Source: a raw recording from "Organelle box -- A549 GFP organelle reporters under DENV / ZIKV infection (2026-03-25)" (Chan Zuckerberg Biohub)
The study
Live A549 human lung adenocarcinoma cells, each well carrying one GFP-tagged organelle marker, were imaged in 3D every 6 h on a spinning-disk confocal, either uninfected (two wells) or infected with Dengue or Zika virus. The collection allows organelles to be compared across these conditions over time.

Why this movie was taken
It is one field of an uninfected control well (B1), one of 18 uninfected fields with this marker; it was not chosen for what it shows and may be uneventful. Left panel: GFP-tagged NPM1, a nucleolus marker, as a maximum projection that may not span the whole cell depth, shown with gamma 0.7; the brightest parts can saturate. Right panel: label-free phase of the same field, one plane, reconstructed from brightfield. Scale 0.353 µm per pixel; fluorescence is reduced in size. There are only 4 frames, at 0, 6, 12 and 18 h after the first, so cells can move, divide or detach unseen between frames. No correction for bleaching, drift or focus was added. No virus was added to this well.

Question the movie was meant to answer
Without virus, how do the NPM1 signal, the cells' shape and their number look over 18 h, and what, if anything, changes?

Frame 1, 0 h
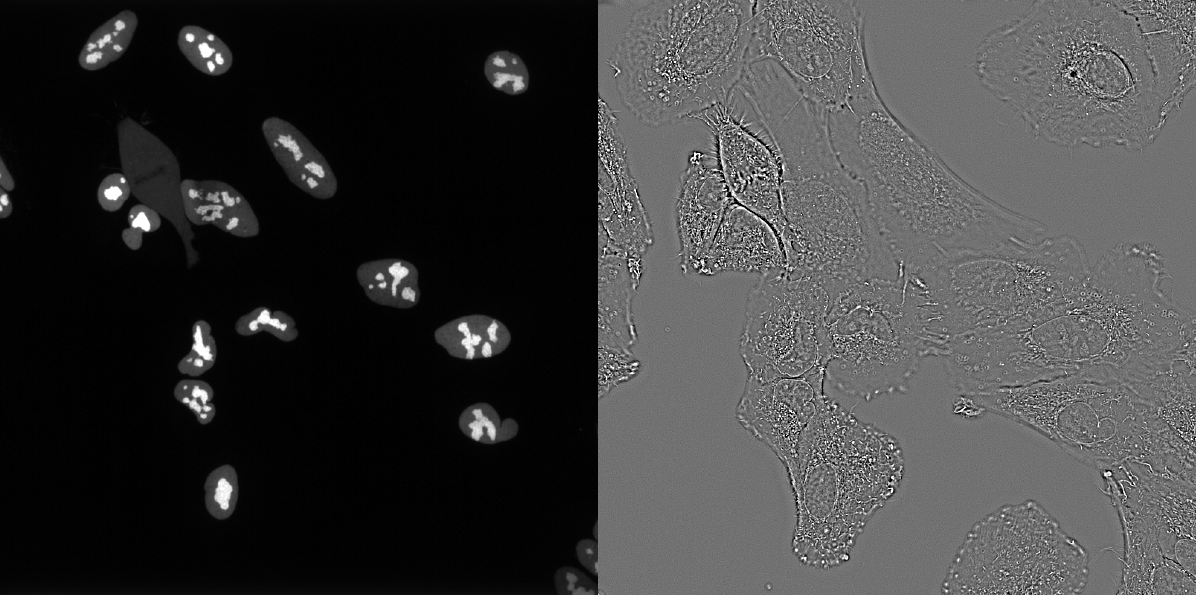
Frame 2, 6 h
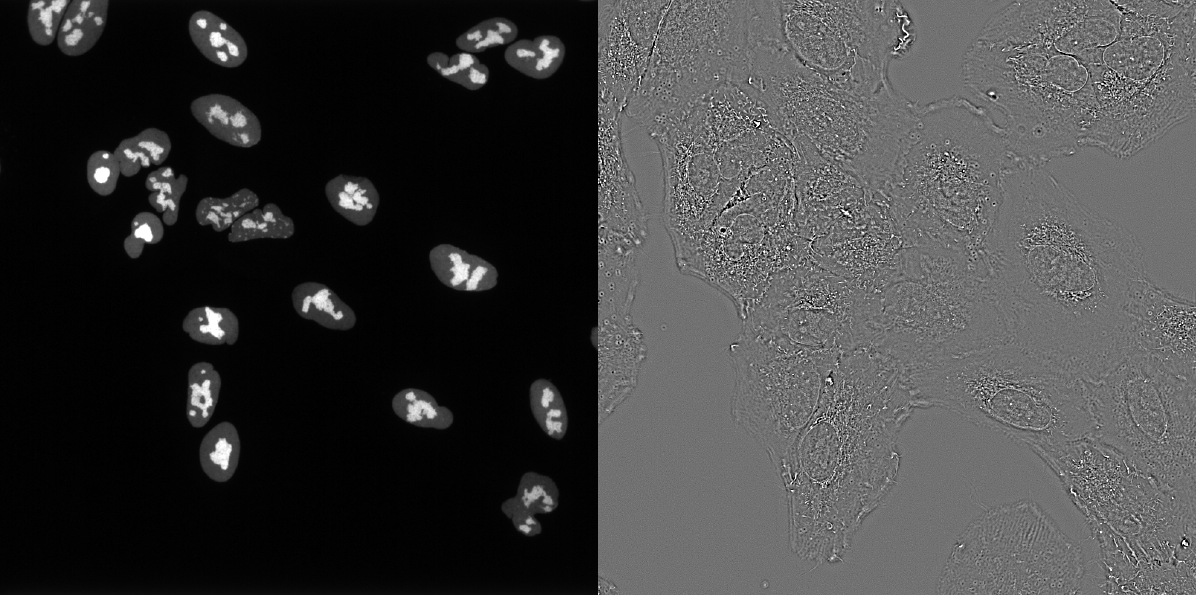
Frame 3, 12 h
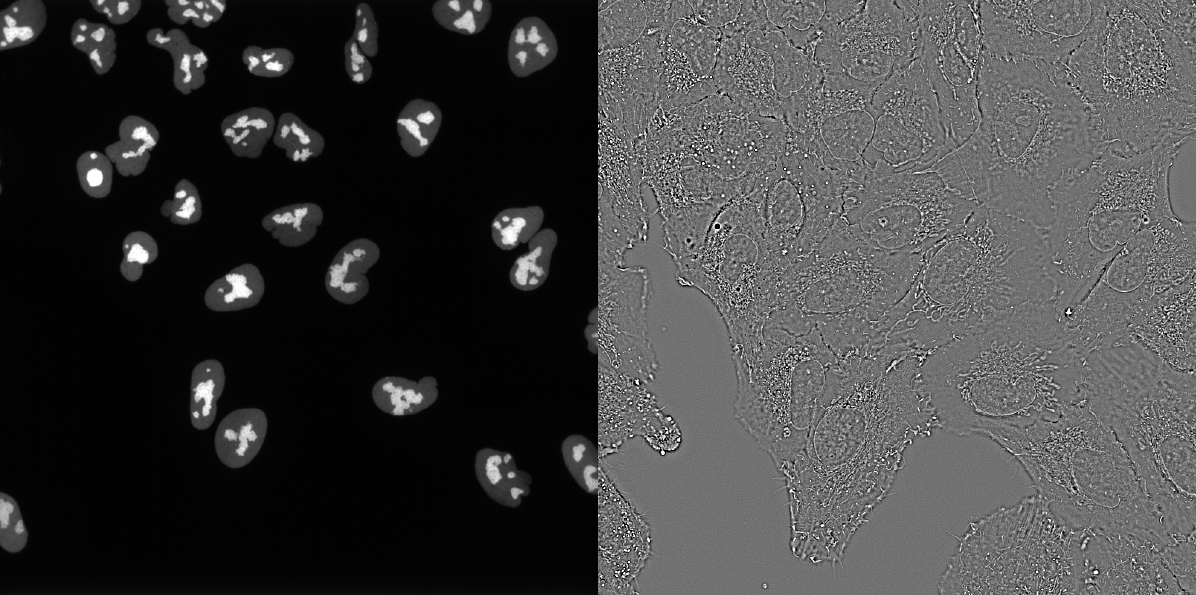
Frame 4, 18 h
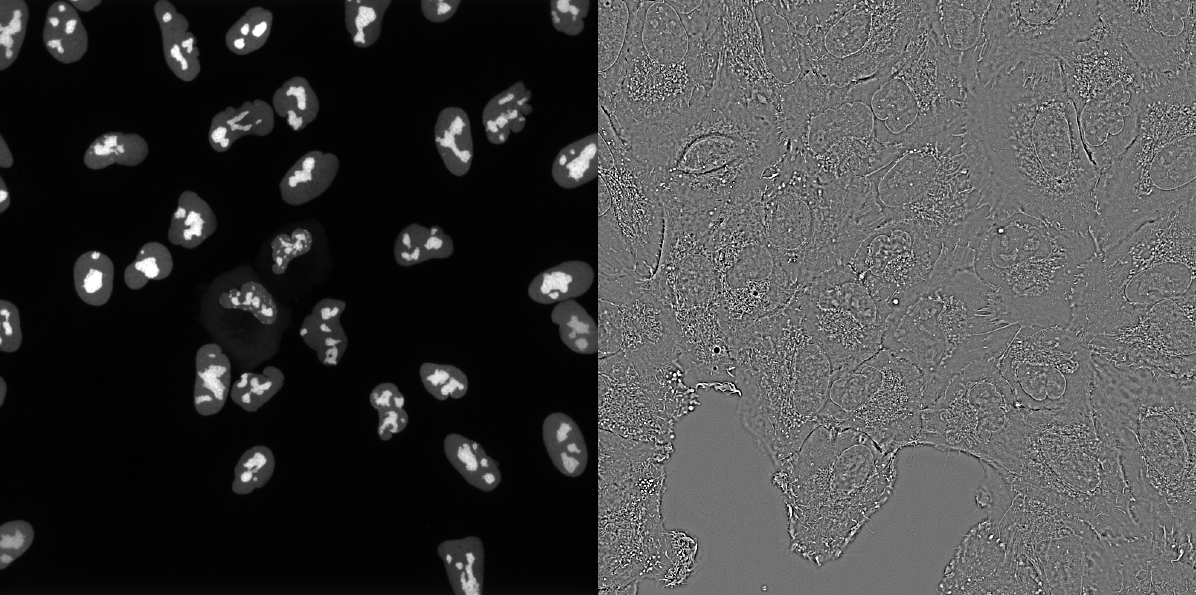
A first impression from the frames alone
Compact nucleoli persist for 18 h in a matched pair, though newly divided neighbours show no such stage. Seen: both nuclei keep one dominant dense nucleolus (plus a satellite or a nuclear bud) in all four frames, while nuclei and nucleoli enlarge. The probable daughters of the 0 h metaphase cell, lying between them at 6 h, already have irregular nucleoli, and other post-mitotic pairs pass through scattered foci and irregular pieces. Inference: compactness is therefore hard to explain as simply being young, which weakens my earlier reading. The pair may share a nucleolar state inherited from one mother, such as fewer active rDNA clusters, lower Pol I output or complete fusion of nucleoli. Known: reduced Pol I activity rounds nucleoli, but nucleoli that grow argue against full shutdown. Saturation may exaggerate the density.

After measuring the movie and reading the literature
Two neighbouring nuclei keep compact nucleoli for 18 hours
Two neighbouring uninfected lung cancer cells each kept one unusually compact, growing nucleolus plus a small satellite for 18 hours, but they were not seen to come from one division, and across four uninfected fields other neighbouring nuclei did not match in compactness more than chance would give.

What cannot be shown comes first. No division joining the two cells was filmed, and no readout of rRNA synthesis, rDNA or Ki-67 exists, so descent and mechanism are untested. The claim kept is narrow: 2 of 2 named nuclei stay compact in 4 of 4 frames.

The nuclei lie side by side at the edge of a group in an uninfected field. Each has one solid nucleolus and a satellite near the envelope; the satellites and a nuclear bud identify the cells throughout. Neither divides. Nuclear area rises from about 900-1,000 to 1,400-1,700 pixels and nucleolar area by 40-83%, which argues against nucleolar shutdown.

They are outliers. Compactness is 0.79-0.90, against a median of 0.36 in 307 other records. None of 16 other automatically linked four-frame uninfected nuclei stays above 0.7. Clipping covers 37-77% of the nucleolar pixels, but a contour below clipping keeps the pair at the 95th-100th percentile, and they lead size- and brightness-matched nuclei. Roundness alone is less extreme; the second nucleolus is triangular. A maximum projection could still merge lobes stacked in depth.

Youth is not a sufficient cause: both nuclei begin in the smallest tenth but are of ordinary size, and still compact, at 18 h. Probable daughters of the metaphase cell beside them are irregular at 6 h. Elsewhere, though, probable daughters each have a single dominant nucleolus at 6 h, and one early-G1 nucleus becomes compact while its probable sister does not. Six-hour gaps would hide a short compact stage, so the first reader's contrast is not general.

Does the match mean inheritance? Without this pair, 75 neighbour pair-records match in compactness no better than shuffled nuclei (p=0.26), and no single frame shows it. Nucleolar number does match at 6 h, but not at 0, 12 or 18 h. Neighbours are not proven sisters, so the test is weak. The nearest paper opened found equal nucleolar number in only 19-24% of HepG2 sister pairs, as random pairing predicts; active rDNA clusters are also shared slightly unequally.

The best account is two cells at the compact end of normal variation, each keeping its arrangement as it grows (about 55%). General nucleolar memory supports it: number and dominance correlate at about 0.67 over 6 h, and nucleoli are known to become fewer and larger. Against it, other nuclei this compact rarely stayed so: at most 1 of 5 links. Something shared by these two, including low Ki-67 or descent, therefore remains open.

The record reports none of this and has no paper. What is new is one example, chosen after the fact; filmed sisters and unsaturated stacks would decide it.

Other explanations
1. Sister cells sharing a nucleolar state (active rDNA clusters, Ki-67 level, rDNA chromatin). For: adjacency, similar size and GFP, parallel growth, both extreme together; number matching at 6 h. Against: division unseen; compactness not matched in other neighbours; published sister counts near random. Tests needed: filmed sisters, UBF or rDNA FISH; not available. About 20%.
2. Low Ki-67 or slow cycling. For: Ki-67 loss rounds nucleoli; neither cell divides in 18 h. Against: steady growth; no Ki-67 readout. About 10%.
3. Lower Pol I output or nucleolar stress. Against: nucleolar area rises 40-83%, NPM1 contrast is in the ordinary range, 43rd-82nd percentile. Needs nascent-RNA labelling. About 5%.
4. Being young. For: both nuclei are in the smallest tenth at 0 h. Against: compact still at ordinary size at 18 h. About 5%.
5. Imaging: projection can stack separate lobes into one outline, thick nuclei look small and bright (nucleoplasm at 92nd-95th percentile early), and clipping hides texture. Against: non-clipped contour and size-matched comparison still extreme, and compact when flatter at 18 h. Depth cannot be tested. About 5% as the whole cause.

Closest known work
Nearest: PMC2658736 (opened): HepG2 daughters have equal nucleolar number in 19-24% of pairs, as random pairing predicts; HeLa similar. Same question, whether daughters match; differs in using counts 4 h after seeding of mitotic cells, not compactness over 18 h in A549. Left as new: only one example of a neighbouring, not proven sister, pair with matched compactness lasting 18 h.
PMC2475583 (opened): competent NORs are shared slightly unequally between HeLa and LEP daughters; says nucleolar number is not heritable through mitosis. No interphase shape tracking.
PMC6879204 (passages opened): nucleoli become fewer and larger through the cycle and take hours to round up after fusion. No matched pairs.
PMC13144362 (passages opened): Ki-67 loss rounds, and more Ki-67 makes irregular, nucleoli in HeLa; perturbation, not spontaneous neighbours.
PMC11018602 (passages opened): single round nucleolus in adipocyte differentiation; other cell type and arrest.
PMC13726607 (opened, no passage matched): clustering of acrocentric arms; abstract only used.
PMC10513380 (not opened, abstract): rRNA transcription maintains nucleolar structure.

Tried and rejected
Fixed multiples of nucleoplasm as contour lost low-contrast nuclei (missing values lowered the percentiles at 2.5x and 3x); replaced by a per-nucleus half-max contour and re-ranked.
Saturation, nuclear size and brightness were tested as sole causes and found insufficient.
Neighbour matching, pooled: compactness p=0.22 with the pair, 0.26 without; circularity p=0.88-0.94; spread, contrast p=0.06-0.07; number, area, nuclear solidity p=0.02-0.05. Eight features, no correction, cells repeated across frames. Frame by frame without the pair: number p<0.001 at 6 h but 0.27-0.57 otherwise; area p=0.008 at 12 h only; compactness never. Not claimed as inheritance.
Persistence of other compact nuclei: 0 of 2, 0 of 3, 1 of 5 links, against my first statement that compactness is generally kept.
'main third' nucleus, 0.78->0.77->0.39->0.47: if the hand-picked positions are one cell, its compactness was lost; identity unverified.
Infected wells: compact nuclei seen, but infection per cell is unknown, so no comparison. Two automatic daughter matches 14 and 21 px off were discarded.

